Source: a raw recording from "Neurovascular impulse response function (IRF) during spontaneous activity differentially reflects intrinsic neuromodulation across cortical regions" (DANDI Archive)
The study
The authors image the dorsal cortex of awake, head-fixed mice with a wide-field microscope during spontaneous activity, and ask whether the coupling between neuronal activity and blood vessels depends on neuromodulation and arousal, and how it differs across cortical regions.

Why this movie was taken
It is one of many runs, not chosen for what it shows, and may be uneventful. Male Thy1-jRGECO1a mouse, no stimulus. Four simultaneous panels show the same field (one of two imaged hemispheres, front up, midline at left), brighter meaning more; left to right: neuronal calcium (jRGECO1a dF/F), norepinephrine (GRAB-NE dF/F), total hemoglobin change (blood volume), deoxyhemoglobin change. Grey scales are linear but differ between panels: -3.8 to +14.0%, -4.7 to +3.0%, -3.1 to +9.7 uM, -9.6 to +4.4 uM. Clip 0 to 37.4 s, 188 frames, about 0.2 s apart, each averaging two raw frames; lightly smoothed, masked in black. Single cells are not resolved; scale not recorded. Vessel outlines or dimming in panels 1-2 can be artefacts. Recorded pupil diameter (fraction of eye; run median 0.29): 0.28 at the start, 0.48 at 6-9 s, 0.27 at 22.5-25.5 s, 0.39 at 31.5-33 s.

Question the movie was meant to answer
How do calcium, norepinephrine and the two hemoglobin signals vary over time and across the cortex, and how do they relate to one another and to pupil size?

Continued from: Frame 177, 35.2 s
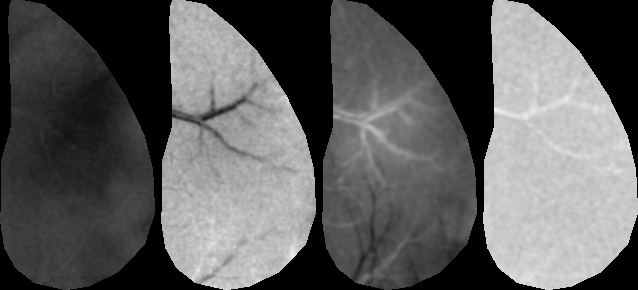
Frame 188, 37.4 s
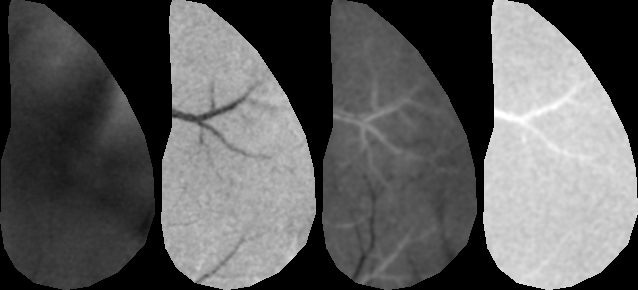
The cortex settles into low-volume rest, then small pyramidal groups restart separately. Central calcium stays below baseline, while a narrow lateral band rises at 37.0 s and strengthens by 37.4 s, joined by a frontal patch. Central and medial cortex remain silent, so this is regional recruitment rather than another broad burst. The clip ends too soon to judge its blood response.

Total hemoglobin drains from central arterioles and tissue to near baseline. Deoxyhemoglobin rises along the frontal vein by 36.0 s and remains high, consistent with slower inflow and continuing oxygen extraction. A posterior vessel carrying both hemoglobin signals is probably a vein; the adjacent depleted tree lacks deoxyhemoglobin contrast, supporting constricted arterioles.

GRAB-NE fluctuates around zero from frame to frame with no clear trend, near the level it held in the quiet, small-pupil stretch from 16 to 25 s. Norepinephrine has therefore probably already returned to its resting level, as the pupil narrows (0.33 to 0.32).

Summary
Pyramidal populations fire in coordinated bursts, arterioles dilate about 0.5 to 2 s later, and oxygen-rich inflow lowers deoxyhemoglobin in tissue and veins. The strongest activity is one sustained epoch from 2.6 to 7.4 s, with peaks at 3.2 to 3.4, 4.8 and 7.2 s and never below about 6% over the field. Smaller bursts came at 13.2 to 14.4, 17.2 to 17.8, 25.2, 26.6 and 28.4 s, and a second long series at 29.8 to 33.4 s. Hyperemia followed, peaking near 5.0, 8.0, 15.0 (anterolaterally), 18.2, 26.4 to 26.8, 31.4 and 33.2 s. Because vessels lag, blood volume often fell while calcium rose (7.2, 32.2 s) and rose while calcium collapsed (8.0, 30.8, 33.0 s).

Norepinephrine probably rose once clearly, from about 3 s, with a broad high at 7 to 10 s that is somewhat greater at the front; it returned near its resting level by about 14 to 16 s. A second rise, at about 28 to 33 s, was small and uncertain.

Between bursts (9.6 to 12.4, 22 to 24, after 35 s) central calcium fell, blood volume drained and venous deoxyhemoglobin rose, as expected when inflow wanes while oxygen use continues. The clip ends in such a low-volume state, with only small frontal and lateral populations active.

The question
Partly answered. Over the field, total hemoglobin follows calcium by about 1.0 s (correlation 0.9), and deoxyhemoglobin falls with a similar lag, sometimes before volume peaks (0.8, 13.8 s). Calcium is patchy, strongest centrally; blood volume is broader and vessel-centered, weakest frontally; norepinephrine is the most uniform. Uncorrected GRAB-NE moves opposite to blood volume and is uncorrelated with pupil size; after allowing for the blood signal it follows the pupil moderately (about 0.6), driven mainly by the first episode. Neither norepinephrine rise clearly precedes its dilation: the pupil was widening by 1.5 to 3 s and again by 25.5 to 27 s. Broad but weaker bursts also occur with a small pupil (25.2 s), and hyperemia occurs with high norepinephrine (8.0 s) or a wide pupil (33.0 s), so neither prevents coupling. Whether norepinephrine weakens or shortens blood responses stays unresolved: lag explains the opposition at 7.2 s, and absorption and motion contaminate GRAB-NE.

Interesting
1. A posterior branching tree falls further below baseline than its neighbors whenever the cortex is quiet (12.0, 23.0, 37.4 s). It fills in step with central arterioles and lacks the deoxyhemoglobin contrast of veins, so it is probably arteriolar, with locally high constrictor tone. Fairly sure of the identity, less of the tone, which the choice of baseline could mimic. Two-photon diameter imaging with artery labeling, with and without adrenergic blockers, would test this.

2. The frontal vein switches from low to high deoxyhemoglobin (7.2 versus 37.4 s; within about a second near 35 s), and loses total hemoglobin briefly near burst onsets (25.2, 28.4, 30.4 s). The second resembles the early draining-vein decrease reported at locomotion onset (PMC11931294). Drainage may report the balance of inflow and oxygen use over a wide territory. The changes are clear, their cause less so, and motion could contribute. Measuring venous flow, diameter and oxygen tension with movement tracking would separate these.

3. After central bursts, calcium falls below baseline, deepest anterolaterally (16.0 s), while lateral and frontal groups fire alone at 37.4 s. This could reflect network inhibition or adaptation, with areas recruited separately. Fairly sure of the dips, unsure of mechanism. Laminar electrophysiology, interneuron imaging and behavioral video could test it.

